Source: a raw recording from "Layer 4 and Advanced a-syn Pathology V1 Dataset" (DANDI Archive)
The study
Alpha-synuclein preformed fibrils, which seed Lewy-like aggregates, were injected into mouse primary visual cortex (V1), and neuronal calcium was later imaged there in vivo. Layer 4 was followed 3-6 months after injection; another mouse line was used for advanced pathology.

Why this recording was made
It is one of many runs, not chosen for what it shows. It is a spontaneous activity run in live Scnn1a-Cre:GCaMP8s mouse 1388, 4 months after injection; the file does not say whether this mouse got fibrils or was a control. Two-photon imaging shows GCaMP8s, targeted mainly to layer 4 excitatory neurons; it brightens when they fire and does not label aggregates. Left: fluorescence, fixed contrast. Right: same field, dF/F above each pixel's 30th percentile in this clip (black 0%, white +117%); fine speckle is noise, embossed edges are tissue motion. Raw rate 10 Hz; 4 raw frames averaged per frame (0.4 s), so faster changes are blurred. The clip (0-59.6 s) is raw frames 1079-1678 of 3000, rigidly aligned and smoothed. Scale not recorded; the view may be rotated or mirrored; bleaching is not corrected.

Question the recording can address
What spontaneous calcium activity, if any, do the labelled cells in this field show over one minute, where, and when?

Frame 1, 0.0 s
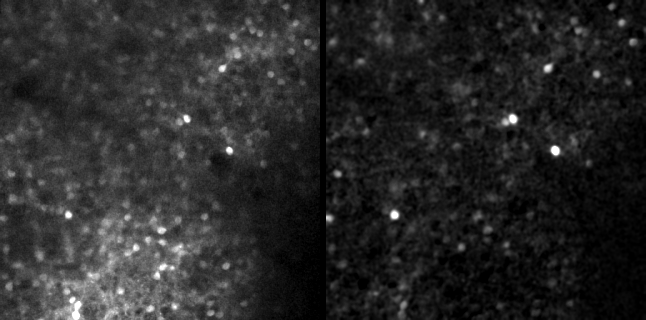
The excitatory neurons of layer 4 in primary visual cortex are sparsely active as the clip opens. In mouse V1 generally, these cells receive thalamic input, excite one another locally and pass activity on to layer 2/3, with inhibitory neurons, unlabelled here, restraining them. Even without a stimulus, thalamic and recurrent input and arousal state drive occasional spikes. Each spike opens voltage-gated calcium channels, and calcium binding brightens GCaMP8s in the soma, so the signal follows firing indirectly and outlasts it.

Three compact somata are well above their own baselines: one beside a dark gap that is probably a blood vessel, one in mid-field with a weaker active neighbour touching it, and one farther off near the densely labelled patch. A fourth and several fainter cells are moderately raised, while most show little change. Their onsets precede the clip, so I cannot tell whether they began firing together.

Many somata in the dense patch are bright in raw fluorescence yet near baseline in dF/F, which suggests strong expression or high resting calcium rather than a current burst. The dim flank probably has less labelling or poorer optical access, so its quiet is uninformative. The next minute tests whether activity recurs, spreads or synchronises; it cannot reveal synuclein pathology.

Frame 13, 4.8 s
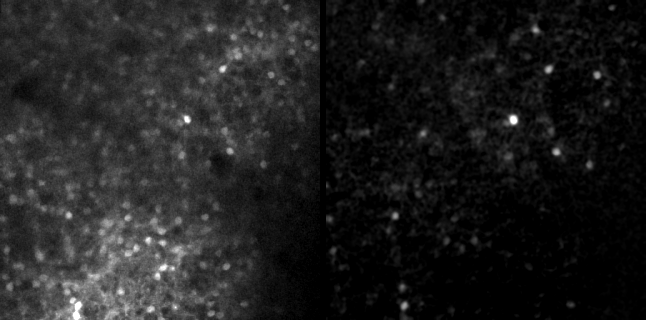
The active layer 4 neurons now follow separate courses while two brief shared rises pass through the field. Diffuse signal, largely neuropil, peaks near 0.4 s, sinks by 2.4 s, rises again at 3.2 s and is low by 4.8 s, so common drive to the fine processes probably comes and goes within a second or two, with slight focus drift perhaps adding to the final fall. The vessel-side neuron stays strongly raised until about 2.0 s and the one near the dense patch until about 3.2 s; both then decline to modest levels, while the mid-field neuron remains at the display ceiling. Its touching neighbour brightens briefly at 0.4-0.8 s and fades, so adjacent cells do not share one time course.

As firing slows, pumps and exchangers clear calcium and GCaMP8s releases it. Isolated-spike signals from this sensor usually decay within about a second, so the slower declines probably include some continued, dwindling spikes. The mid-field cell is probably still firing repeatedly, although clipping hides its individual bursts.

A few other neurons rise moderately around 3-4 s, including one toward the upper flank, together with the second diffuse rise. No travelling front is resolved.

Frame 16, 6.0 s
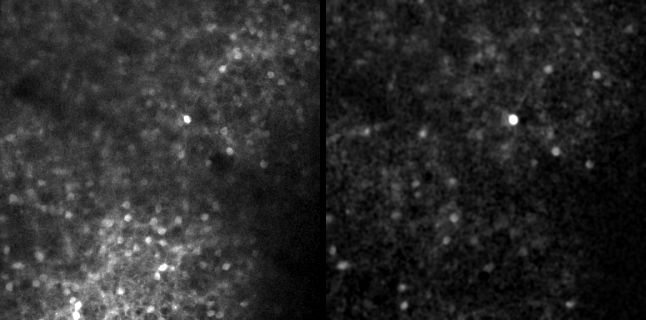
Layer 4 activity becomes broader at the end of this interval. From 4.8 to 5.6 s most cells stay quiet or fade, including the one toward the upper flank. By 6.0 s the diffuse signal rises across much of the field within one frame, and several somata brighten, notably near the upper edge of the dense patch and at its far side. Shared input, or recurrent excitation among these neurons, probably recruits cells and their neuropil together. No front is resolved at 0.4 s per frame. However, the dim flank also rises slightly, and some cells dip at 5.6 s and recover, so a small focus shift may contribute.

The mid-field neuron stays at the ceiling throughout, so its sustained firing did not depend on this rise. At 6.0 s a faint thin line appears near it, possibly a dendrite or axon carrying calcium, though its parent cell is uncertain. The vessel-side neuron remains only modestly raised.

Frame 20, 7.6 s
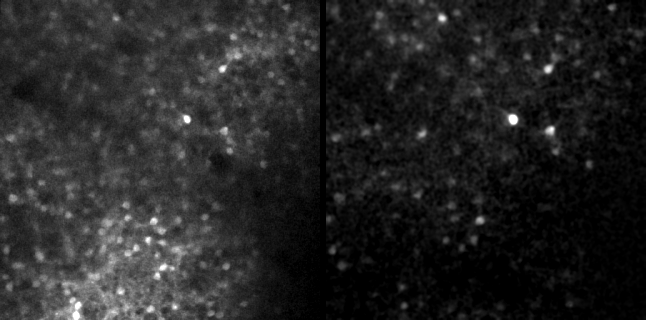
Layer 4's broad activation is brief: diffuse signal peaks near 6.4 s and falls below its 6.0 s level by 7.6 s, most clearly around the dense patch. Shared drive probably wanes and calcium is cleared from the fine processes, although the raw patch dims too, so a focus shift may deepen the fall.

Individual neurons nevertheless start new bursts as the background drops. A cell near the upper edge of the field rises by 7.2 s and strengthens at 7.6 s. At 7.6 s a neuron in the upper part of the dense patch also brightens within one frame, as does one just beyond the vessel-side neuron, which itself fades. A cell toward the far upper flank had already peaked at 6.4 s and declined. These scattered, staggered onsets favour cell-specific input or local recurrent excitation over a single common event. Focus drift alone would not easily produce such opposite changes in nearby cells.

The mid-field neuron remains at the ceiling, consistent with continued firing across both the rise and the fall.

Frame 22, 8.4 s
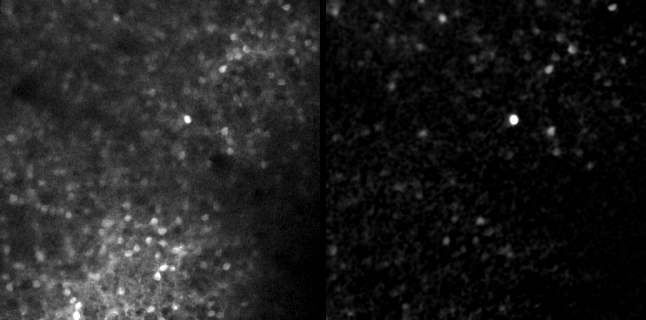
Layer 4 activity keeps subsiding: diffuse signal falls again through 8.4 s, and most neurons that were raised at 7.6 s weaken over one or two frames. The cells near the upper field edge, in the upper dense patch and just beyond the vessel-side neuron lose about a quarter to two fifths of their signal, yet all are still well above baseline. This fits firing that has slowed while calcium is cleared and the sensor unbinds it, though such gradual declines could also include a few further spikes.

A few neurons run the other way. One at the far upper corner beyond the vessel side strengthens at 8.0 and again at 8.4 s, and one in the upper cell cluster brightens at 8.4 s. The raw image looks crisper at 8.4 s, so a small focus shift could contribute, especially to the single-frame rise.

The mid-field neuron stays at the ceiling. At 7.6 s a thin curved process appears to reach its soma, making it a likelier parent than before, but the process is lost by 8.0 s. Its calcium may have fallen faster than the soma's, or it may have left focus.

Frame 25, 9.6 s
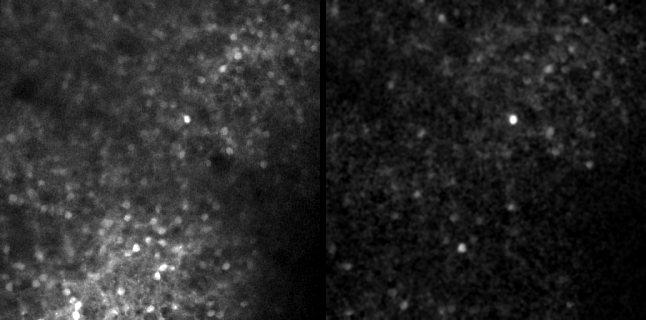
Layer 4 turns over its active cells: one neuron starts a strong burst while several earlier ones fade. In the upper part of the dense patch, a soma is faintly raised at 9.2 s and jumps by 9.6 s in both raw fluorescence and dF/F, while most neighbours barely change. That selectivity argues against focus drift and favours a burst of spikes driven by input reaching this cell, although its source is unknown. A dimmer cell beyond the vessel-like gap climbs over the interval.

The far upper-corner neuron dims from its 8.4 s level, as does the cell in the upper cluster, so neither rise was sustained. The vessel-side neuron dips at 9.2 s but is modestly raised again by 9.6 s. The mid-field neuron remains at the ceiling, still consistent with repeated firing.

Diffuse signal rises slightly at 8.8 s, falls at 9.2 s and rises more broadly at 9.6 s, mainly in the upper tissue and little in the dim flank. Neuropil may be starting another shared activation, but the raw image is softer, so focus could contribute; the following frames must show whether it persists.

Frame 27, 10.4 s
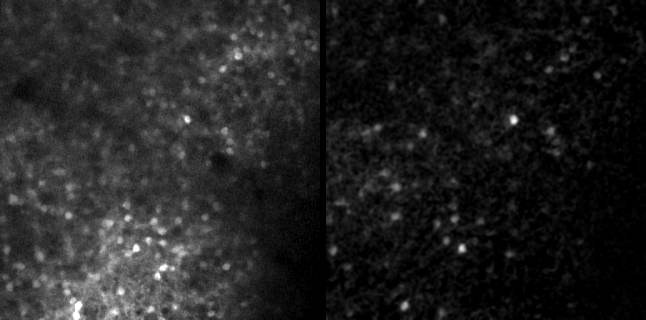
Layer 4's shared rise lasts only about one more frame, leaving activity in scattered neurons. Diffuse signal remains raised at 10.0 s, then falls sharply by 10.4 s across the upper field and toward the dim flank, but less on the opposite side. There, several somata, including one at the far edge of the dense patch, stand out more by 10.4 s. Local recurrent excitation or input could sustain these cells as shared drive wanes, but a tilted focus shift could also produce this regional contrast.

Two neurons in the upper cluster brighten at 10.0 s and remain visible as their surroundings darken, which favours calcium rises of their own. The small group beside the vessel-like gap peaks near 10.0 s and weakens; the cell beyond it also fades.

The dense-patch neuron that burst at 9.6 s climbs further to a peak at 10.0 s and eases by 10.4 s, so it probably kept firing beyond its onset. The mid-field neuron remains near the ceiling, though its bright core shrinks.

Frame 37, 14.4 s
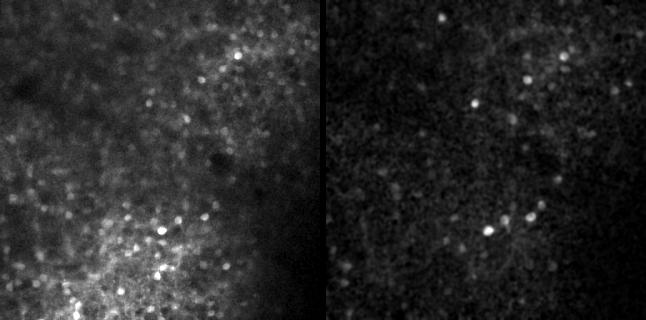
Layer 4 passes through a lull, then recruits a group of neurons almost at once. Diffuse signal and most somata sink to a low near 11.6 s, perhaps deepened by focus drift. The mid-field neuron, active for over 10 s, declines gradually to about a third of its early level by 14.4 s; the dense-patch neuron that burst at 9.6 s also declines. Their slow falls probably reflect dwindling firing as well as calcium clearance.

By 13.6 s two neurons in the upper tissue have brightened, and both stay active, while a cell near the dim flank flashes and is weaker by 14.4 s. Then, between 14.0 and 14.4 s, four neurons in a row along the upper margin of the dense patch go from near baseline to strong signals within a single frame, one reaching the ceiling, as a neuron in the upper cluster jumps too and diffuse signal doubles. The raw somata brighten while many nearby cells do not, so this is probably firing rather than focus change. Shared input or fast mutual excitation could recruit these cells together; the frames resolve no firing order within 0.4 s.

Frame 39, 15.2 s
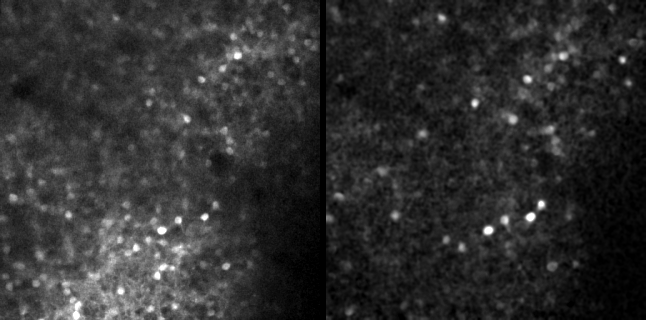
Layer 4's new ensemble strengthens and gains members. In the row along the upper margin of the dense patch, the neuron already at the ceiling stays there, while the two cells at the end nearest the dim flank climb to the ceiling or close to it by 14.8 s and hold through 15.2 s. The cell between also peaks at 14.8 s, then eases, and two somata beyond the row's other end brighten modestly. Continued strengthening after the joint onset suggests repeated spiking, probably from shared input or mutual excitation. Clipping and 0.4 s averaging prevent a firing order or a direction of spread being established.

The middle cell's signal extends into a short stalk, probably a proximal dendrite. Fainter fibres beneath the row fade by 15.2 s while the somata stay bright.

Elsewhere, several neurons beside the vessel-like gap brighten by 15.2 s, one in the far upper tissue appears, the neuron near the upper field edge holds its level, and the mid-field neuron, which had been declining, brightens again. Diffuse signal is also near its peak. A slight focus change could contribute to the weaker rises, but not readily to the row's strong, sustained signals.

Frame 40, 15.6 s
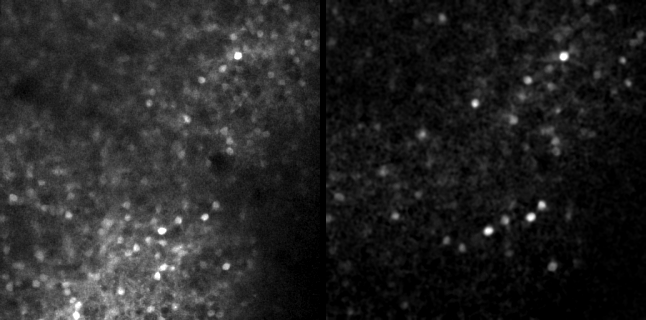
Layer 4's shared activation recedes while its strongest neurons stay active. Diffuse signal falls across the field within 0.4 s, most deeply around the dense patch, probably because common drive to the fine processes wanes and their calcium clears, though a small focus shift could add to the drop. In the row along the patch's upper margin, the brightest somata remain near the ceiling, the end cell dims slightly and the middle cell and its stalk fade. Calcium from the preceding bursts could account for this persistence without continued firing at full rate.

Against that decline, one neuron in the upper cluster, already strongly raised, climbs further to the ceiling and also brightens in raw fluorescence, with faint thin lines extending from its soma that are probably dendrites. A rise this selective suggests continued or renewed spiking driven by cell-specific or local input. A neuron at the dense patch's flank facing the dim tissue strengthens more modestly, while the one that appeared in the far upper tissue by 15.2 s is already fading.

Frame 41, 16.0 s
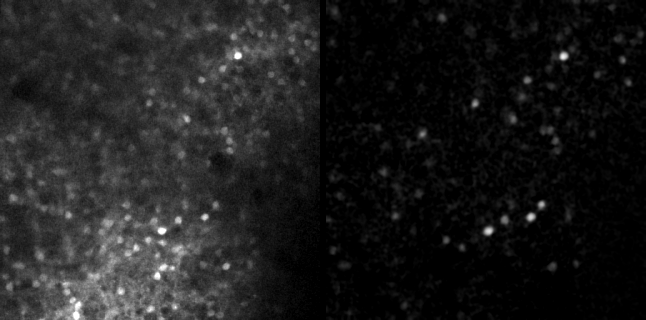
Layer 4 goes further into the quiet phase. Diffuse signal drops again across the field within 0.4 s, so the fall that began at 15.6 s continues, and no neuron starts a strong new burst. Common drive to the neuropil is probably still waning, though a small focus shift could exaggerate the drop.

Calcium persists in the somata that had been most active. The upper-cluster neuron that had just climbed to the ceiling dims only slightly, but the thin lines extending from it are almost gone. Thin dendrites have more membrane per unit volume, so they usually clear calcium faster than the cell body, which would explain this order, although faint lines are also lost more easily in noise.

The row along the dense patch's upper margin stays active but is running down: the two cells nearest the dim flank lose about a fifth of their signal in this one frame, and the middle cell about a quarter. The neuron on the patch's flank also weakens, so its rise was brief. Beside the vessel-like gap, fading neuropil leaves a small group of weakly raised somata more distinct, without evidence of new firing.

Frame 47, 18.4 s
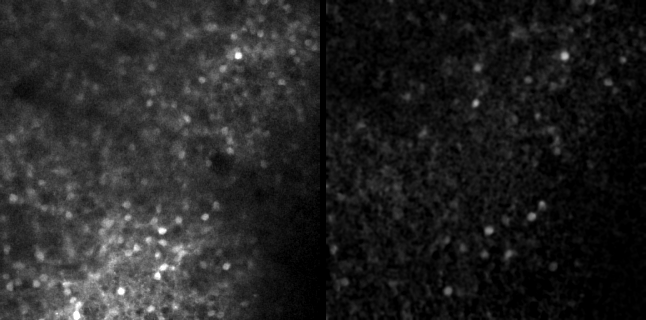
Layer 4's ensemble winds down as other neurons take over, and a slower shared rise then begins. In the row along the dense patch's upper margin, the middle cell nearly vanishes by 17.2 s and the two end cells fade to moderate levels, while the brightest soma stays strong until about 17.6 s before dimming. These unequal declines over two seconds suggest that firing tapers at different times in each cell, rather than one shared input ending.

Just inside the row, a neuron faint at 16.8 s bursts at 17.2 s and is weak again by 18.4 s. Deeper in the patch, another switches on at 17.2 s and stays raised. Neurons in the upper tissue also switch on at 16.8 and 17.6 s. These staggered onsets, mostly during low diffuse signal, favour cell-specific or local input.

From 17.6 s, diffuse signal builds gradually across mid-field, sparing most of the dim flank. Neuropil activity is probably returning, but without matching somatic recruitment slow focus drift remains possible.

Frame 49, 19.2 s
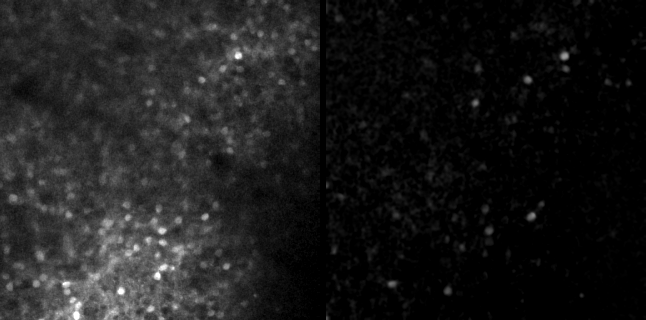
Layer 4's gradual shared rise does not develop into a wider activation. Diffuse signal begins to recede at 18.8 s, first toward the dim flank, and by 19.2 s has dropped across most of the field, with a faint remnant in mid-field on the side away from that flank. Waning common drive to the neuropil could explain this, although a tilted focus shift could also produce the uneven loss.

A few neurons become active against that decline. One in the upper cluster, still moderately raised, strengthens by 18.8 s and holds, while a small soma beside its brightest neighbour also appears. A cell on the far side of the dense patch strengthens in both frames. These selective rises favour cell-specific or local input over focus change.

In the old row, the formerly brightest soma and the end cell fade, but the neuron next to the end cell stays raised, probably still spiking at a modest rate. The deep-patch neuron reaches its brightest at 18.8 s and has dimmed by half at 19.2 s.

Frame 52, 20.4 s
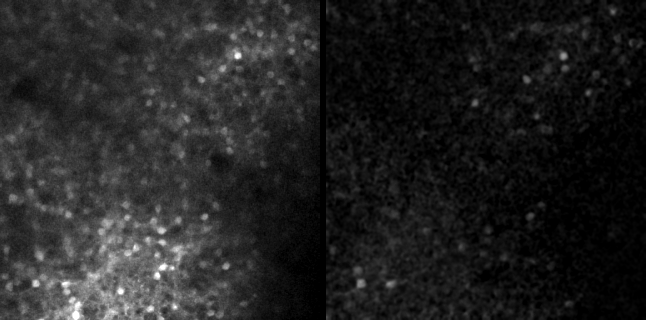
Layer 4 sinks into a brief lull, then begins another shared rise as a small group of neurons switches on. Diffuse signal is low at 19.6 and 20.0 s, then increases by 20.4 s across most of the field, most clearly around the dense patch. Common input may be re-engaging the neuropil, but a one-frame rise this broad could also include a focus shift.

Two adjacent neurons at the patch's far side, away from the dim flank, appear at 20.0 s, before that rise. One strengthens clearly by 20.4 s, while the nearby cell already active there dips and recovers. Their earlier onset makes local excitation or input shared by this small group plausible, though the frames cannot show that it triggered the wider rise.

Earlier bursts wind down: the upper-cluster neuron and its brighter neighbour fade, as do the old row's last strong cell and the deep-patch neuron, probably as firing dwindles and calcium clears.

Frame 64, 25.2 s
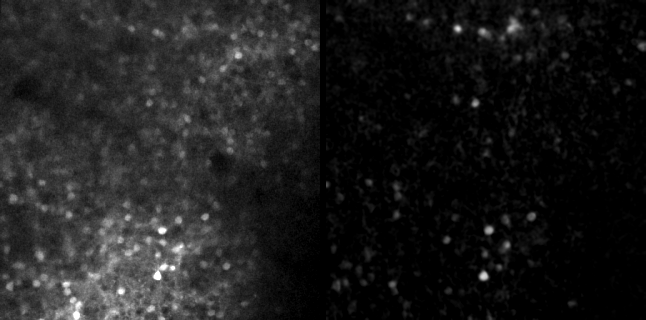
Layer 4 recruits two separate groups of neurons while diffuse signal stays moderately raised, peaking near 20.8 and again at 22.4-22.8 s. By 21.2 s a neuron within the dense patch bursts strongly, with thin branches extending from its soma that are probably dendrites. It stays at the ceiling through 24.4 s and dims by 25.2 s, but the branches are gone or barely visible by 23.6 s, again consistent with faster calcium clearance in thin processes.

Neurons near it join later: several small somata appear by 22.0 s, and the soma that had been brightest in the patch-margin row is recruited again, rising from 22.0 s to a strong level by 22.8 s and staying raised. The rest of that row returns only weakly, so this is not a replay of the earlier group. The order allows local recurrent recruitment, but shared input with unequal thresholds would look similar.

Near the upper field edge, one neuron rises at 22.0-22.4 s, then neurons on both sides of it by 24.4 s, so no single direction of spread is evident. Diffuse signal falls to a low by 25.2 s while both groups persist. The far-side pair fades, one cell sooner than the other.

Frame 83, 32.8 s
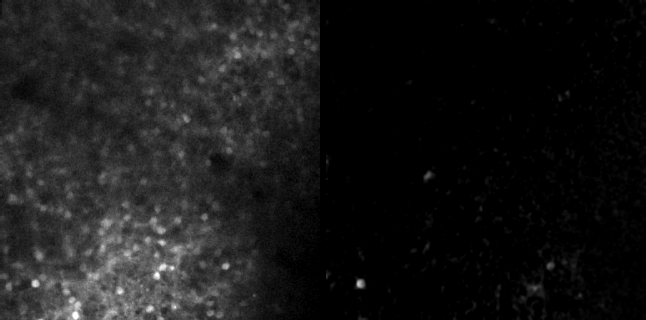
Layer 4 drops abruptly into its sparsest state so far. Between 26.4 and 26.8 s diffuse fluorescence falls across the whole field by nearly a tenth, then recovers only partly. No group of somata dims as sharply, and the pattern of inactive cells is unchanged, so a lost focal plane is an unlikely explanation; a fall in shared drive to the neuropil is probable, though a general brightness change cannot be excluded. The dense-patch and upper-edge groups fade through this step and are faint or lost by 28.8 s. A weak diffuse rise at 28.8 s carries streaked edges, so tissue motion may explain much of it.

Individual neurons still switch on. One on the patch's far side jumps at 26.4 s and is gone within about 2 s, one along the upper edge peaks near 28.8 s, and a different mid-field neuron from the long-firing one appears by 30.4 s and holds. At 31.2 s the patch and dim flank brighten while the upper tissue stays dark, with crescent-edged cells that point to motion, but a neuron on the dim-side flank genuinely peaks at 32.0 s.

A far-side neuron, one of the pair that appeared at 20.0 s, then climbs strongly from 32.4 s against the quiet background, favouring input specific to that cell.

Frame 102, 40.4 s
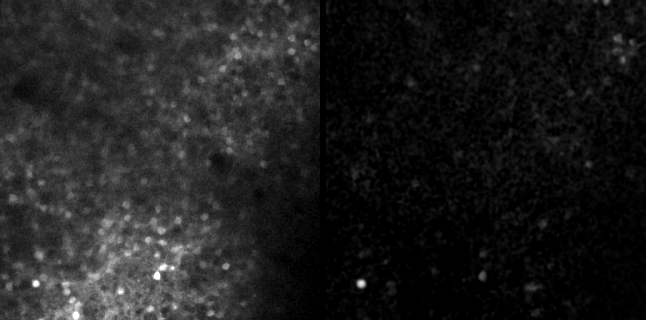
Layer 4 moves out of its sparsest state through small, shifting groups of neurons while one cell stays strongly active. The far-side neuron remains at or near the display ceiling throughout, its bright area largest around 36.8-38.0 s. More than seven seconds outlasts calcium decay after one burst, so it is probably firing repeatedly, whether or not its neighbours are active.

Elsewhere activity turns over faster. The mid-field neuron that appeared at 30.4 s fades by 35.2 s. The cell on the dense patch's dim-side flank, already past its main peak, keeps a moderate level until about 34.4 s and then weakens, and two others near that flank appear at 35.2 s, then fade. Three upper-tissue neurons are raised at 36.8 s; one strengthens by 38.0 s as its partners fade. By 40.4 s about four adjacent somata at the upper cluster's far corner brighten together, also in raw fluorescence, which favours shared input or mutual excitation.

Diffuse signal rises around 36.8-38.0 s, but its streaked texture suggests that motion contributes; a weaker rise follows at 40.4 s.

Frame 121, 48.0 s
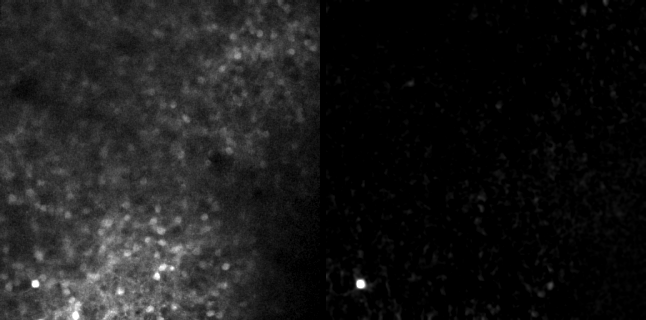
Layer 4's small-group activity peaks and then collapses into a lull, while the far-side neuron pauses and bursts again. One soma of the four-cell corner group climbs close to the ceiling at 41.2 s and is already falling as diffuse signal peaks across most of the field at 41.6 s, its partners fading around it. Around the same time the dense-patch neuron that fired at 21-25 s brightens again beside a smaller active neighbour. By 42.8 s the shared rise is gone and these cells are weak, while a neuron on the patch's dim-side flank peaks separately. Common drive probably recruits some cells briefly, without keeping the group together.

The far-side neuron falls to a faint level by 44.0 s, recovers from 45.2 s and regains the ceiling by about 47.2 s, also brightening in raw fluorescence. With almost every other soma quiet, its renewed firing probably depends on input specific to it or on its own excitability. Faint lines beside it may be dendrites, though motion could produce them. At 45.2-46.0 s the patch and dim flank brighten while the upper tissue darkens, but the cells carry crescent edges, so this is probably tissue motion rather than a regional burst.

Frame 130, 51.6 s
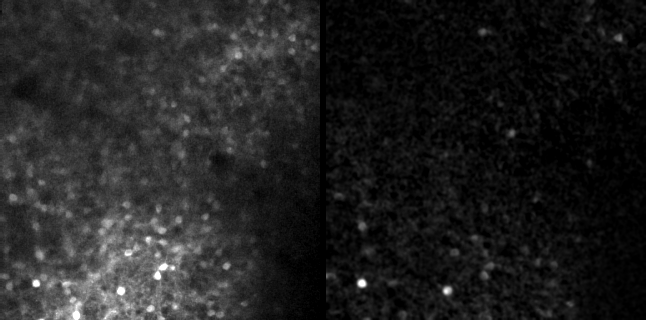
Layer 4 emerges from the lull through staggered recruitment, while the far-side neuron stays at or near the display ceiling. Its renewed activity now outlasts ordinary sensor decay from one short burst, so it is probably still spiking repeatedly, although its signal eases by about a fifth from 50.4 s, perhaps as its firing slows.

A neuron near the upper field edge, one of those active at 22-25 s, switches on at 49.2 s and slowly weakens, while two others farther into the upper tissue brighten only briefly. The diffuse rise at 49.2 s has streaked edges, so motion probably contributes to it. From 50.4 to 51.2 s several dense-patch somata become modestly raised, and the deep-patch neuron that was active at 17-19 s reappears by 51.2 s, then strengthens by 51.6 s in both raw fluorescence and dF/F. A mid-field cell and one in the far upper corner join at 51.6 s.

Diffuse signal also rises at 51.2–51.6 s, with less streaking. Returning shared drive could be engaging these neurons, though a focus shift may add to the weaker changes.

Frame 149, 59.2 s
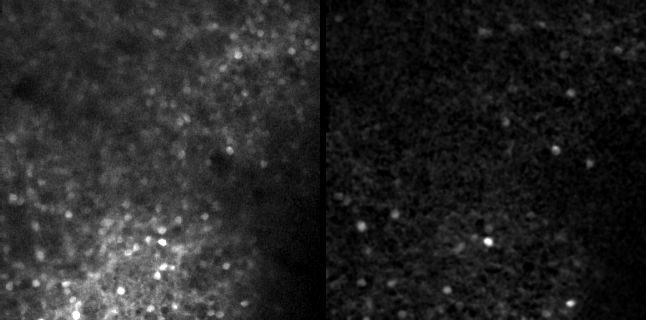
Layer 4 hands activity from its longest-firing neuron to new cells as the minute ends. The far-side neuron is still near the ceiling at 52.8 s, then declines over several seconds to a faint level by 59.2 s, probably as its firing dwindles. The deep-patch neuron dips near 52.4-52.8 s, rebounds by 54.0 s and fades after 55.2 s, while most other cells are quiet.

Diffuse signal rises at 54.4-55.2 s as several upper-patch somata become moderately raised, suggesting shared input. One cell in that group emerges by 56.8 s, strengthens at 58.0 s and reaches the ceiling at 59.2 s while its neighbours weaken. This selective climb, also visible in raw fluorescence, favours cell-specific or local drive. A far-side neighbour peaks near 58.0 s and stays raised.

The vessel-side neuron that was active at the start flashes at 56.0 s, fades within about a second and rises again by 59.2 s, so its silence in between was not loss from view. By 59.2 s a dim-side patch neuron also strengthens and several scattered cells are active. Diffuse signal rises too, though embossed patch texture suggests motion contributes.

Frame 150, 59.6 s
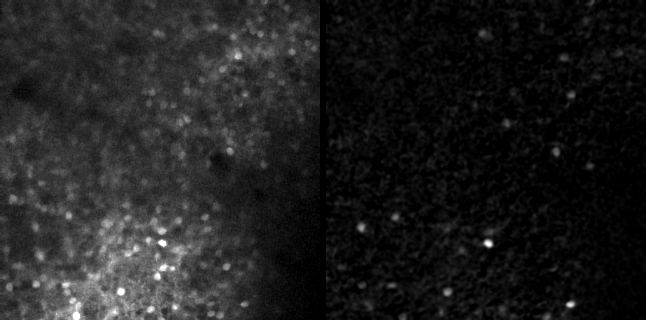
Layer 4's last broad rise recedes within 0.4 s, leaving calcium in the few neurons that were already active. Diffuse signal drops across most of the field, probably as shared drive to the neuropil wanes. The somata also shift slightly together, however, so tissue motion may account for part of both this fall and the rise at 59.2 s.

The upper-patch neuron stays at the ceiling and the dim-side patch neuron stays strong, while the upper-patch neuron's weak neighbours mostly fade. The neuron beside the vessel-like gap and the cell just beyond it dim, so their activity probably peaked near 59.2 s. Two upper-tissue cells stand out slightly more, too weakly to call new bursts.

Over the minute, scattered neurons and small local groups took turns firing, for under a second to more than ten, amid brief diffuse rises. No burst recruited the whole field, and nothing here can be attributed to synuclein.

